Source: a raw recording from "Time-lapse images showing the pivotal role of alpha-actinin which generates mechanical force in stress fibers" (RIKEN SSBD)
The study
The authors examine the role of the actin crosslinker alpha-actinin in stress fibers of mouse C2C12 myoblasts, comparing cells expressing an shRNA against all four alpha-actinin isoforms (knockdown, not knockout) with non-targeting shRNA controls. The dataset holds confocal time-lapse, FRAP and phase-contrast migration movies.

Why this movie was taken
It is one of several recordings of a single-cell migration assay with knockdown or control cells on fibronectin-coated glass or soft gel. Here live knockdown cells were seeded sparsely on a 2.3 kPa fibronectin-coated polyacrylamide gel and grown overnight. Single panel, grey phase contrast, no fluorescence (Nikon BioStation IM, 37 C, 5% CO2). 25 frames, 10 min apart, 0 to 240 min; 0.441 µm per pixel, field 353 x 265 µm. No stimulus or drug is recorded. One of 7 focal planes (2 µm apart) is shown per frame; the chosen plane changes at frame 16 (150 min), so a step in focus or halo there is processing. Contrast is fixed and bright halos may clip; there is no drift or background correction. Stationary blurred rings or shading are probably out-of-focus material or optics, and whole-field brightness changes are probably instrumental (both inferred).

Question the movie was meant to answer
How do alpha-actinin knockdown myoblasts move and change shape on a soft substrate over 4 hours?

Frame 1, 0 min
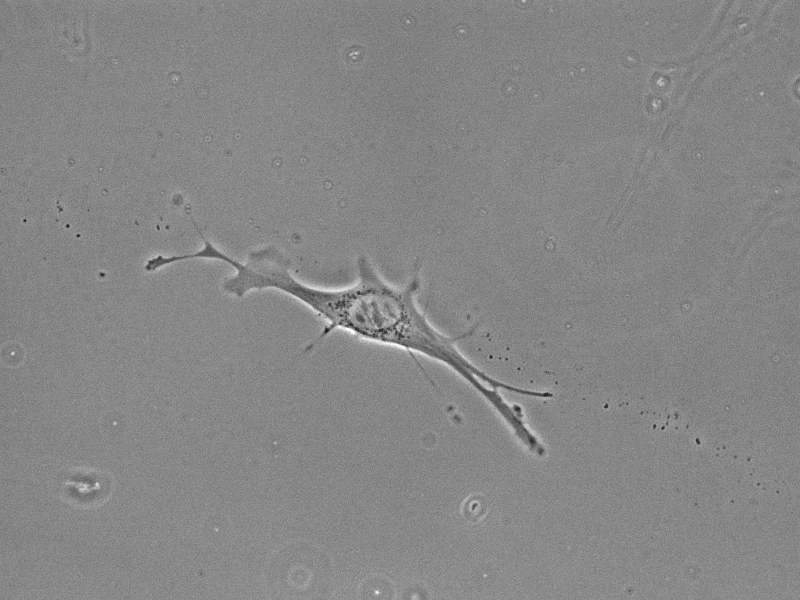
One C2C12 myoblast, with its alpha-actinin isoforms knocked down, lies in focus on fibronectin-coated gel; blurred elongated shapes at the field's edge are probably neighbours at another height. To crawl, a myoblast pushes out thin lamellipodia by actin polymerisation, grips fibronectin through integrins, and uses myosin II to pull the body forward and peel off the rear. Alpha-actinin crosslinks actin in stress fibers and helps tie it to adhesions, so the movie probes how a cell short of it spreads, pulls and detaches on a soft substrate that resists only weakly.

The cell is now stretched along one axis, about 195 µm from tip to tip, with granular organelles packed around an oval nucleus holding several dark bodies, probably nucleoli. One arm carries a thin, fan-like lamella, a likely protrusive site, and continues into a narrow process. The opposite arm splits into two thin tails. Smooth concave edges between anchored spikes suggest that the cortex still bears tension despite the knockdown, and fine fibers on the flanks look like retraction fibers.

Dark specks lie beyond both ends, roughly along the cell's axis. They are probably membrane remnants from earlier tails, which would mean the cell has moved back and forth along this line. One frame cannot establish its current direction.

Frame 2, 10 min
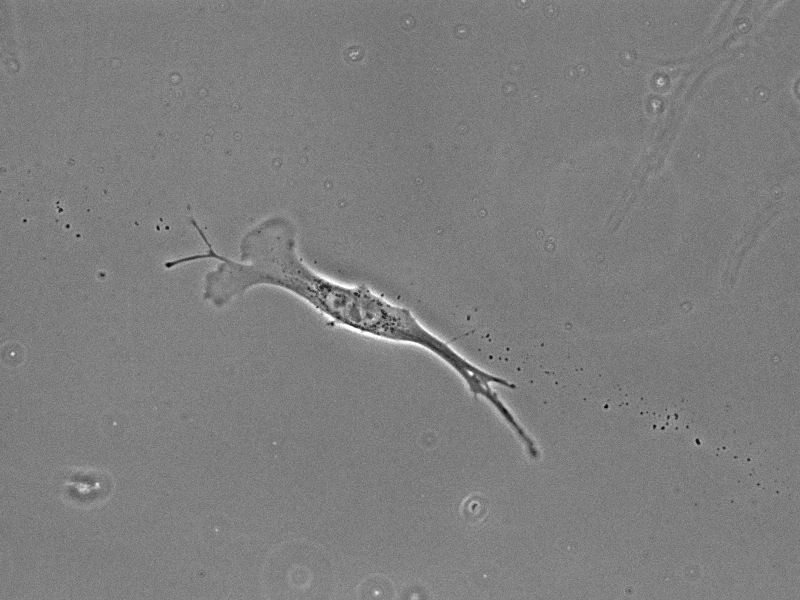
The cell is now polarising and advancing toward the arm with the lamella. Two thin lobes there have spread about 12 µm in 10 minutes, around 1.2 µm/min, one on each side of the narrow process. That process has shortened by several micrometres, so the broad lobes are the active front. Their speed and thinness fit branched actin polymerisation, probably Arp2/3-driven.

The rest of the cell is pulling in. The nucleus has moved roughly 9 µm toward the front, and the spikes anchoring both flanks have let go. The body has become a narrow spindle with brighter halo edges, probably thicker because fewer side anchors hold it flat. One rear tail has shortened by about 16 µm, while the other has thinned but its tip still holds, so release is uneven. Myosin II contraction is the likely driver, suggesting useful traction persists despite the knockdown.

Small dark specks remain on gel the flank has vacated, supporting the idea that the trails are membrane remnants.

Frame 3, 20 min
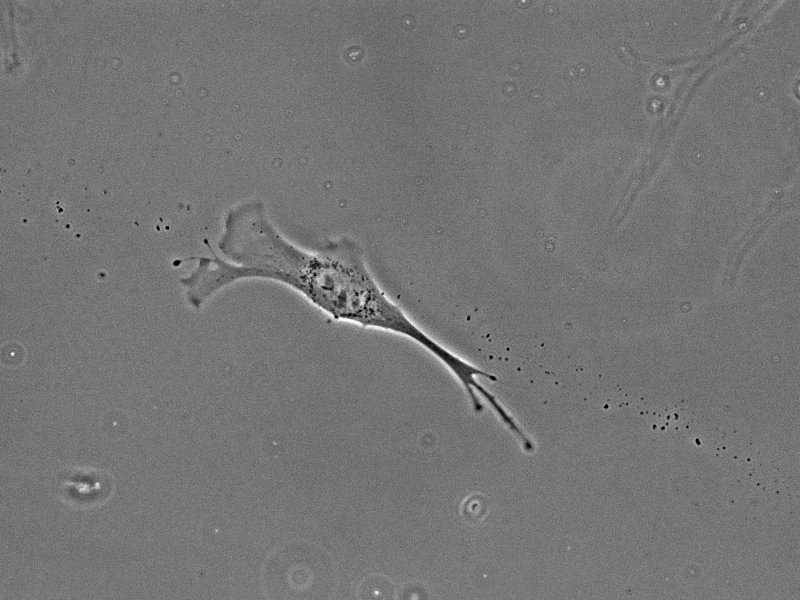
The cell keeps crawling toward its two-lobed front while respreading beside the nucleus. Both front lobes have advanced another 10 µm or so, close to their earlier speed. A new thin lamella now projects roughly 15 µm from one flank, where only a small ruffle stood before. Rac-driven branched actin assembly is a plausible cause. The body is broader and flatter again, so its spindle shape was transient, and fresh side adhesions are probably holding it wide.

The nucleus and organelles have moved about 9 µm forward and toward the new lamella, nearly keeping pace with the front. Between the lobes, the old forked process is being reeled in: the tip of one branch has pulled back about 11 µm, the other about 4 µm, and both now end in dark knobs.

The rear has thinned into a dense stalk. Its two older tails have shortened unevenly, about 9 and 5 µm, while the web beside them has withdrawn to leave a third short, knobbed tail. Adhesions there are probably giving way one by one under contraction.

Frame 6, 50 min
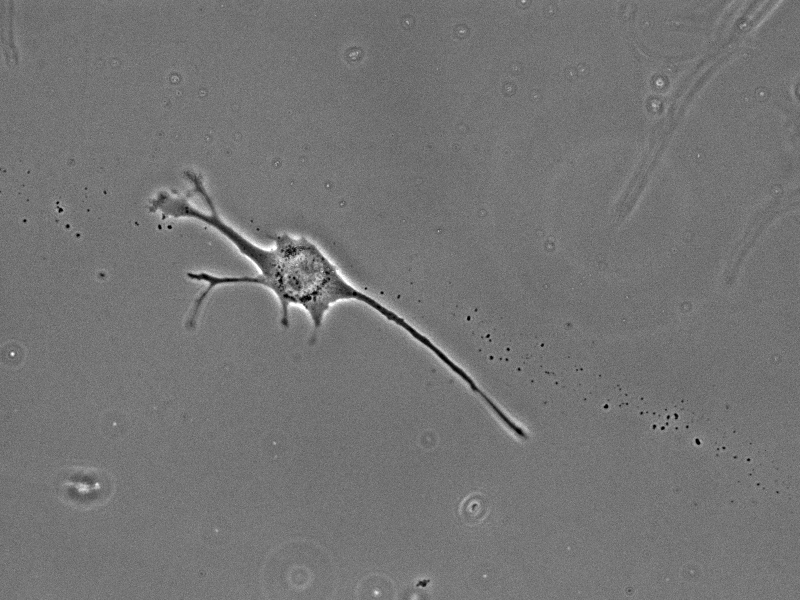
The cell moves from broad spreading into contraction and branching, and may be entering mitosis, but keeps travelling the same way. Its nucleus advances about 18 µm in 30 minutes (0.6 µm/min), while the rear tip shifts only about 5 µm. The rear's side tails are absorbed and the stalk is drawn into one long, thin tail, so its last adhesion is resisting the body's pull.

One front lobe quickly narrows into a forked process. The other stays broad and advances until 40 minutes, then collapses by 50 minutes into a branched arm with small ruffling tips, which reach the old specks. That favours retracing of an earlier path. The flank lamella lasts under 20 minutes, breaking into spikes before withdrawing, and shorter spikes emerge on the opposite flank.

The body becomes rounder and brighter-edged, probably thicker as spread area is lost. The nucleoli, distinct until 30-40 minutes, have mostly faded into a mottled, rounder nucleus by 50 minutes, although the granules around it stay sharp. Nucleoli normally disassemble in prophase, so early mitotic rounding is a good explanation for the contraction. Myosin pull outpacing weakly stabilised adhesions, or reduced Rac-driven assembly, could also contribute; nothing here separates a knockdown effect.

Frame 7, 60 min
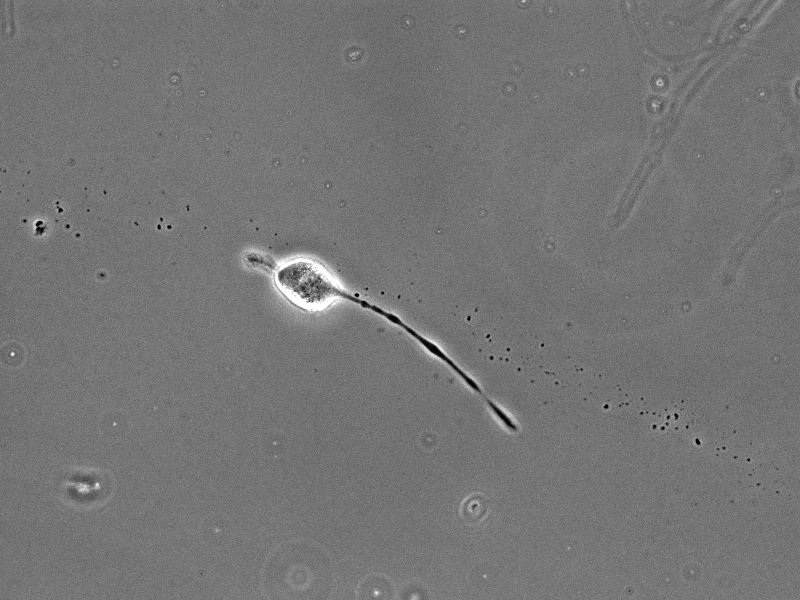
The cell is rounding up, most likely as it enters mitosis, and this ends its forward run. Both branched front arms and all flank spikes have withdrawn; the longer arm's end is about 45 µm farther back, an average of at least 4.5 µm/min, several times faster than the lobes advanced. The body has also shifted about 6 µm rearward, as expected if the tail became the main remaining anchor. Its bright halo and hidden nuclear outline fit a much thicker cell.

At mitotic entry, Cdk1-cyclin B normally dismantles focal adhesions by driving kindlin breakdown (PMC9106588), and Ect2 activates RhoA to stiffen and round the cortex (PMC3763371). The nucleoli had already faded at 50 minutes, which favours this over contractile tension simply tearing weak front adhesions. Partial detachment can produce similar rounding (PMC10165398) and cell damage is possible, and no chromosomes are resolved yet. The rounded lobe left at the front may be a bleb or a collapsed arm remnant.

The tail remains, though its tip has slipped inward about 5 µm. It is now beaded, suggesting that its cytoplasm is gathering into swellings as its cortical support weakens or tension changes.

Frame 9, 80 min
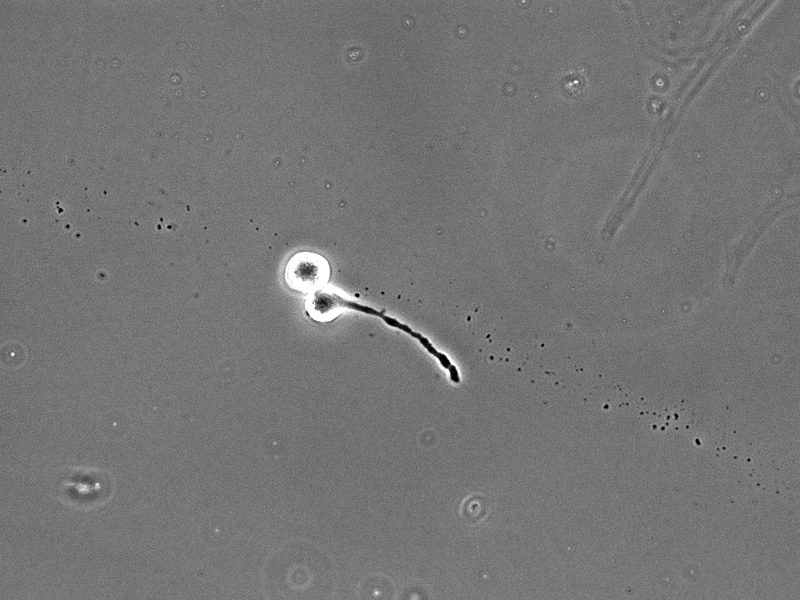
The cell has rounded fully and then appears to divide. By 70 minutes it has absorbed the front lobe and become a smooth oval, and by 80 minutes, about 20 minutes after rounding was first visible, a deep cleft separates two rounded bodies, each with a granular, dark interior. This fits cytokinesis, in which an actomyosin ring pinches the cell between separated chromosome sets. The chromosomes are not resolved and a very large bleb could look similar, but the near-equal bodies and the preceding rounding favour division. The line joining them lies only about 30° from the mother's former long axis, so she has roughly kept her orientation through rounding.

The smaller body keeps the old tail, so the size difference may partly reflect cytoplasm still held there. The tail's tip pulled in by nearly 30 µm in the first 10 minutes, then only about 7 µm, as the tail thickened and its faint neck refilled. Its remaining adhesions are probably slipping.

If this is division, the knockdown has not prevented furrowing here. In other cultured cells, alpha-actinin depletion reportedly speeds division (PMC11467475), but ten-minute sampling of one cell cannot test that.

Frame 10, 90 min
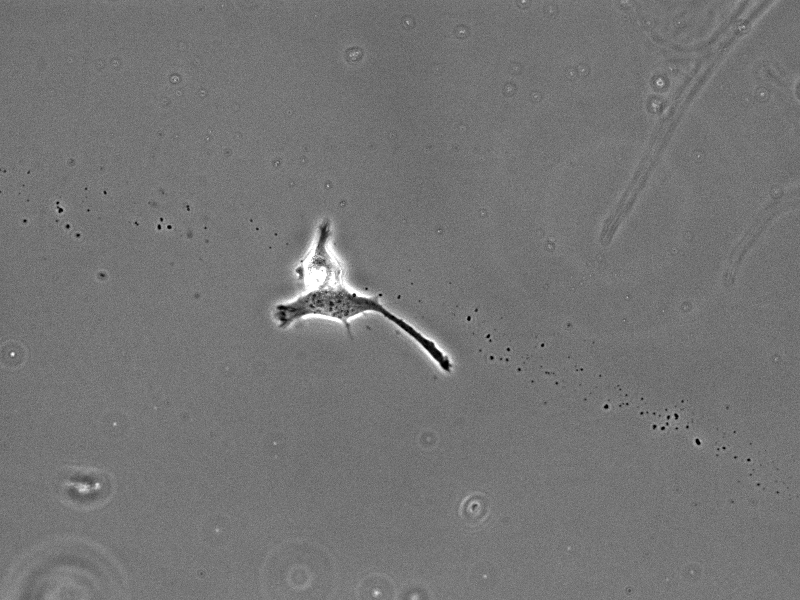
The two bodies are respreading as separate cells, which strengthens the case for division: a bleb would more likely be reabsorbed than put out an arm of its own. As cells leave mitosis, falling Cdk1 activity normally relaxes the rounded cortex and lets integrin adhesions and Rac-driven protrusion restart, which probably happens here.

The daughter that kept the tail is ahead. Its body has flattened enough to lose most of its halo and show scattered granules, and opposite the tail it has pushed an arm with a ruffled, branched end about 12 µm onto bare gel. Its sister has sent a process about 13 µm away from the cleft but remains thick and bright. The retained tail may have given the first daughter a head start by preserving adhesions.

The tail has become straighter and less beaded while its tip has slipped inward about 5 µm, suggesting renewed tension. The daughters still touch, and whether abscission is complete cannot be resolved.

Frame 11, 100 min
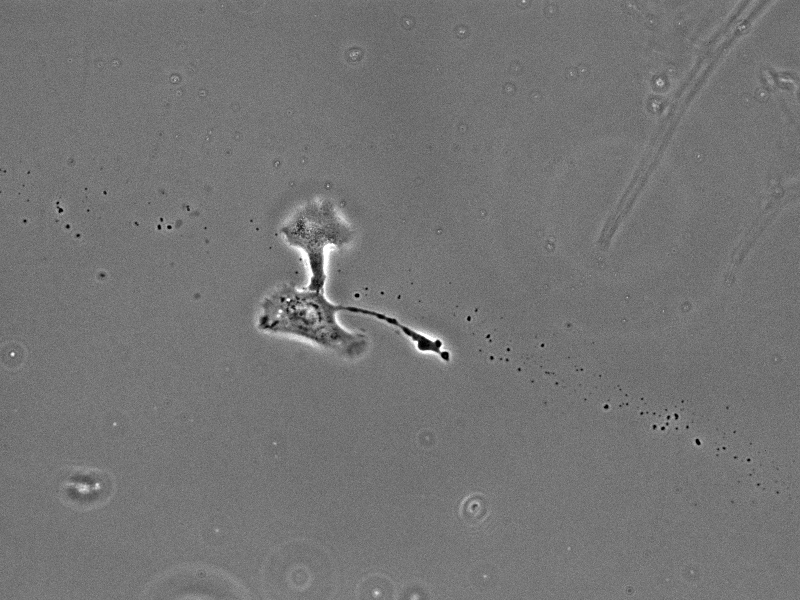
The two daughters are now flattening and pulling apart, which further supports division. The sister that lagged has caught up: in 10 minutes its rounded body has opened into a granular fan about 32 µm wide. Most of its cytoplasm has shifted roughly 20 µm from the cleft, leaving a stalk that tapers to a fine thread at its partner. Restarted lamellipodial actin and new integrin adhesions probably pull it outward. The thread may be the midbody bridge, but abscission remains unresolved.

The tail-bearing daughter has spread its ruffled arm into a broader lamella and put out a new blunt lobe on its free flank. An oval area ringed by dark granules is probably its re-formed nucleus.

Its tail has thinned, curved and beaded again, with swellings gathered at the tip, which has shifted only about 5 µm, mostly sideways. Tension has probably dropped as the new lobes take over anchorage, so the straightening at 90 minutes was transient.

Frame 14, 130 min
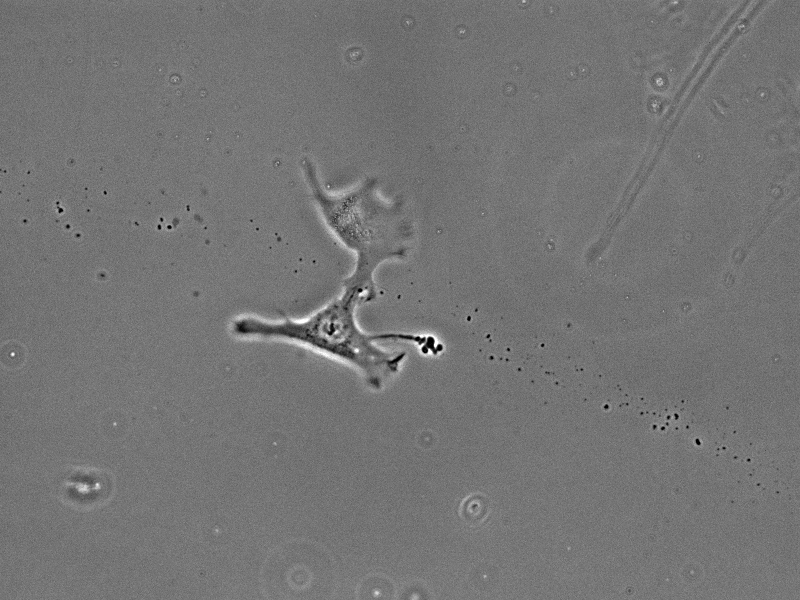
The daughters keep spreading but have not separated: they first draw the bridge out, then rejoin along it. By 110 minutes the stalk has thinned to a thread with dark swellings, spanning a gap of about 23 µm, as expected for an intercellular bridge, though the midbody itself cannot be identified. The sister's lamella then spreads back along the thread, narrowing the gap to about 14 µm by 120 minutes. By 130 minutes a broad process from each daughter fills it. Cytoplasm may be refilling a bridge not yet cut, or two separate cells may be touching or overlapping; phase contrast cannot decide.

The tail-bearing daughter has lengthened from about 50 to 70 µm, with its lobes narrowing into arms. The sister's broad lamella collapses between anchored spikes in the last 10 minutes, so tension is again outlasting protrusion.

The old tail has thinned while its tip rounds into separate beads. They could be shed, like the specks on the gel, or be drawn back into the cell; they are still joined to it by the thin shaft.

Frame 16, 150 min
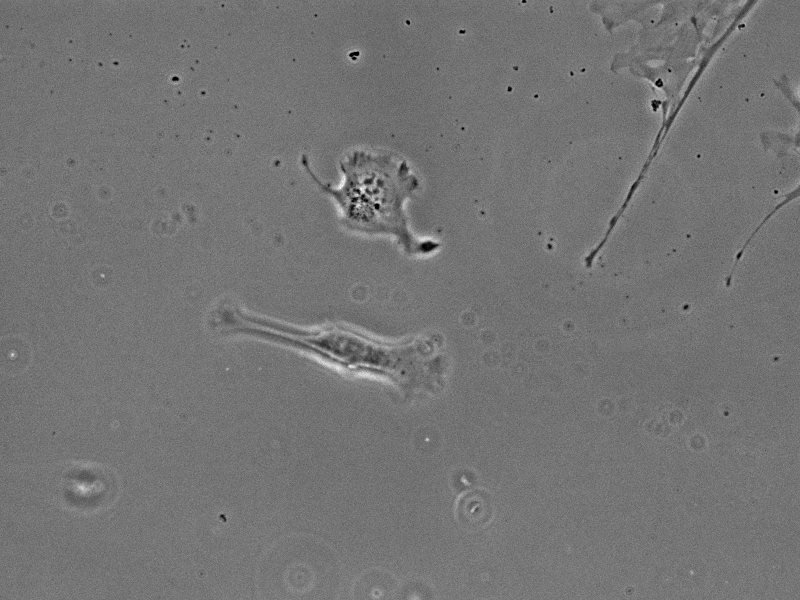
The daughters finally part. By 140 minutes the broad processes joining them have withdrawn, leaving a gap of about 30 µm crossed only by hair-thin fibers from each side. Opposed pulling by both cells probably broke the contact. The fibers could be retraction fibers or bridge remains, so the moment of abscission stays unknown.

The tail-bearing daughter now spreads at both ends, lengthening from about 75 to 100 µm. Its narrow arm extends one way, while its lobes merge into a ruffled fan the other way. The tail's shaft disappears as the fan advances to the beads, which stay in place, so this end is protruding again along the old trail.

Its sister first broadens its lamella, then by 150 minutes has a thin process and a dark-tipped stalk beside a compact, granular body. The plane change explains her sharper granules. It also brings the neighbouring cells at the field's edge into focus as the tail-bearing daughter blurs, so the gel surface probably slopes.

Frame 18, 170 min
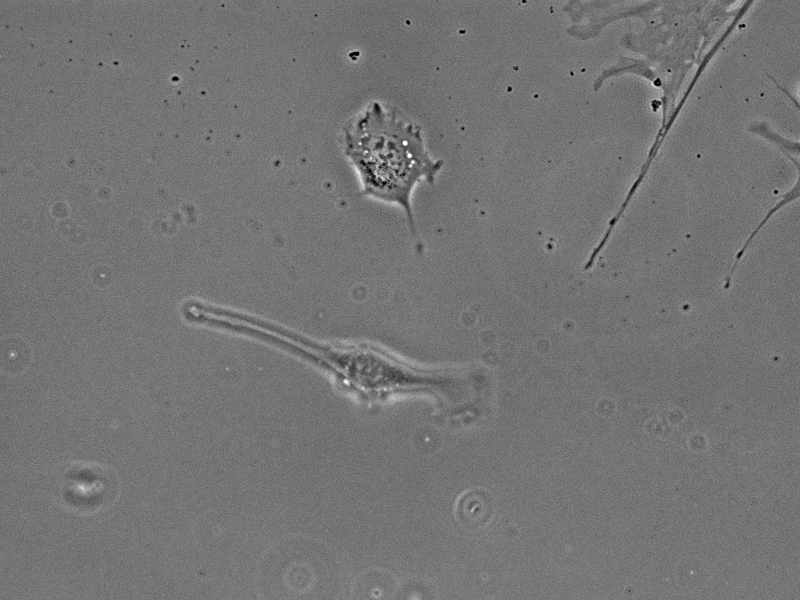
Both daughters are now migrating independently in opposite directions. The distance between their bodies grows from about 70 to 93 µm in 20 minutes, and no bridge is visible between them, although focus could hide a fine thread.

The sister has polarised like a crawling cell. Her ruffled front advances about 20 µm, roughly 1 µm/min, and her body follows almost as fast. She reabsorbs her thin side process by 160 minutes and drains the dark-tipped stalk into a slender tail whose tip barely shifts, so it is probably still anchored. Bright droplets gather around her nucleus; they could be macropinosomes from the ruffles or lipid droplets. Distinct dark bodies within it are probably re-formed nucleoli, fitting early interphase.

The tail-bearing daughter stretches from about 105 to 140 µm. Her fan advances about 20 µm, drawing the body along by some 11 µm, while the opposite arm also extends and its splayed tip becomes blunt. The beads of her old tail have gone by 170 minutes, although smaller specks nearby remain visible. She has therefore probably drawn them in or carried them along, not left them as a trail. The fan's neck then narrows, suggesting that contraction is reshaping it while its front still advances.

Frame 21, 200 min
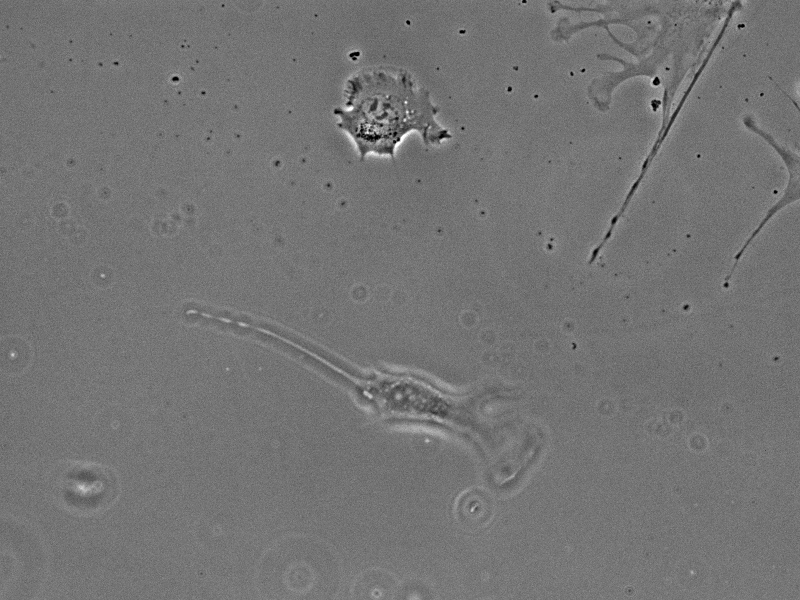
Both daughters keep crawling apart, their bodies now about 126 µm from each other, up from 93 µm, and each now has a clear front and rear.

The sister completes a full crawling cycle. Her tail stays anchored until 190 minutes while it stretches to a faint thread, then disappears by 200 minutes, withdrawing or snapping and leaving a short, concave rear edge between two spikes. Her body advances about 20 µm (0.7 µm/min) as her front broadens into a ruffled lamella with a side lobe. Thus rear adhesions held against traction for some time before failing. Her bright droplets are largest at 180 minutes, then shrink and become fewer by 200 minutes. Growth followed by rapid loss fits macropinosomes, which break up into smaller vesicles as they mature in immune cells (PMC9630563), better than lipid stores, though focus could contribute.

The tail-bearing daughter stretches to about 170 µm. Her body moves about 20 µm and her fan slightly farther, splitting into a small lobe and a larger, turning one. Her opposite arm's tip stays fixed as the arm narrows, so it has become her tail. A short flank process withdraws by 200 minutes.

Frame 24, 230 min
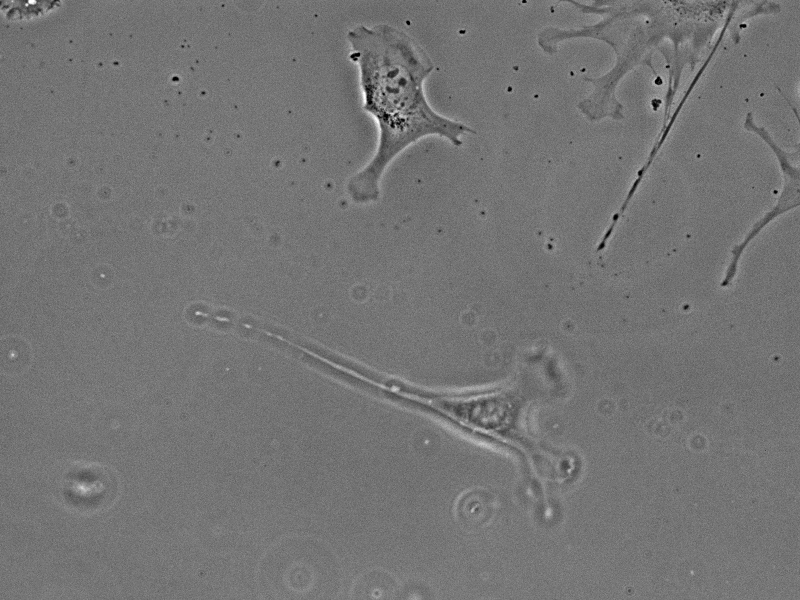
The daughters keep separating, from 126 to about 150 µm between bodies, but the sister loses her simple front-rear polarity. Her front advances about 20 µm, while a process grows about 20 µm from her recently freed rear and widens at its tip into a small lamella by 230 minutes. Since that tip moves outward, it is new protrusion, not a dragged tail; my "clear front and rear" was short-lived for her. Competing Rac-active sites could explain her three-armed shape. Her bright droplets have almost vanished, again favouring macropinosomes.

The tail-bearing daughter's body moves about 35 µm (1.2 µm/min), outpacing her front. Her larger fan broadens at 210 minutes, then breaks into thin, knobbed arms as the smaller lobe expands into a ruffled lamella, so one protrusion wanes as the other takes over. Her tail stretches and beads increasingly, yet its tip slips only about 5 µm. Rear adhesion thus persists under probable myosin-driven traction despite the knockdown.

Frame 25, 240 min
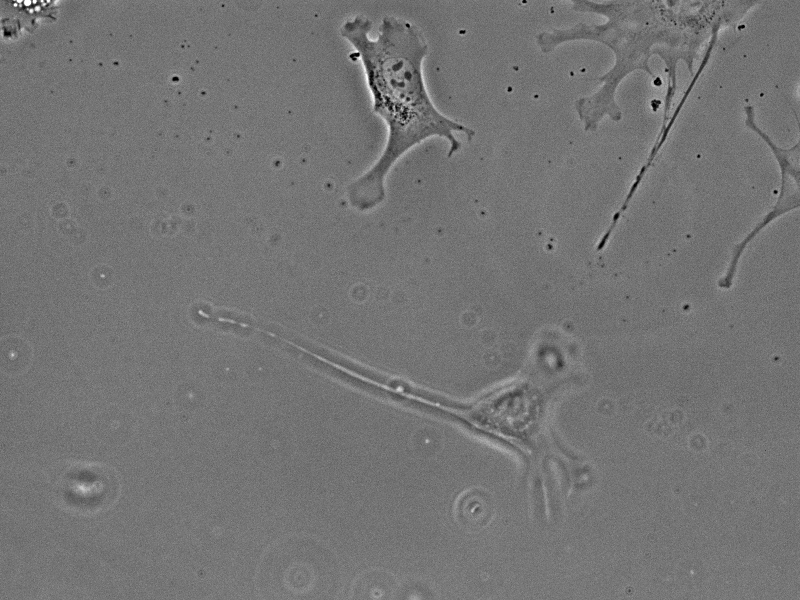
The tail-bearing daughter keeps crawling while her sister nearly stalls, held by competing arms. The crawler's nucleus moves about 12 µm (1.2 µm/min) toward the smaller lobe, whose edge advances about 9 µm and spreads sideways. The curved ruffle there has become a dark ring around a bright centre; a folding ruffle or closing macropinosome is possible, but her other knobbed tips look similar when out of focus. Her old fan's arms stay thin and now lag beside the body. Her tail tip slips only 1-2 µm, so its adhesion still holds.

The sister's nucleus shifts only about 3 µm. Her front and rear lamellae both extend about 4 µm and her side arm forks, so no single protrusion dominates. Her front edge has split into two lobes around a bright-rimmed notch, so protrusion there is becoming uneven too. The bodies barely separate further, because the crawler moves mostly sideways to the line between them.

A neighbour also keeps a long, beaded tail, so slow release is not unique to this daughter. Knockdown myoblasts can crawl and very probably divide on this gel. Non-targeting control cells on the same gel also have long tails, so a persistent tail alone cannot be put down to the knockdown.

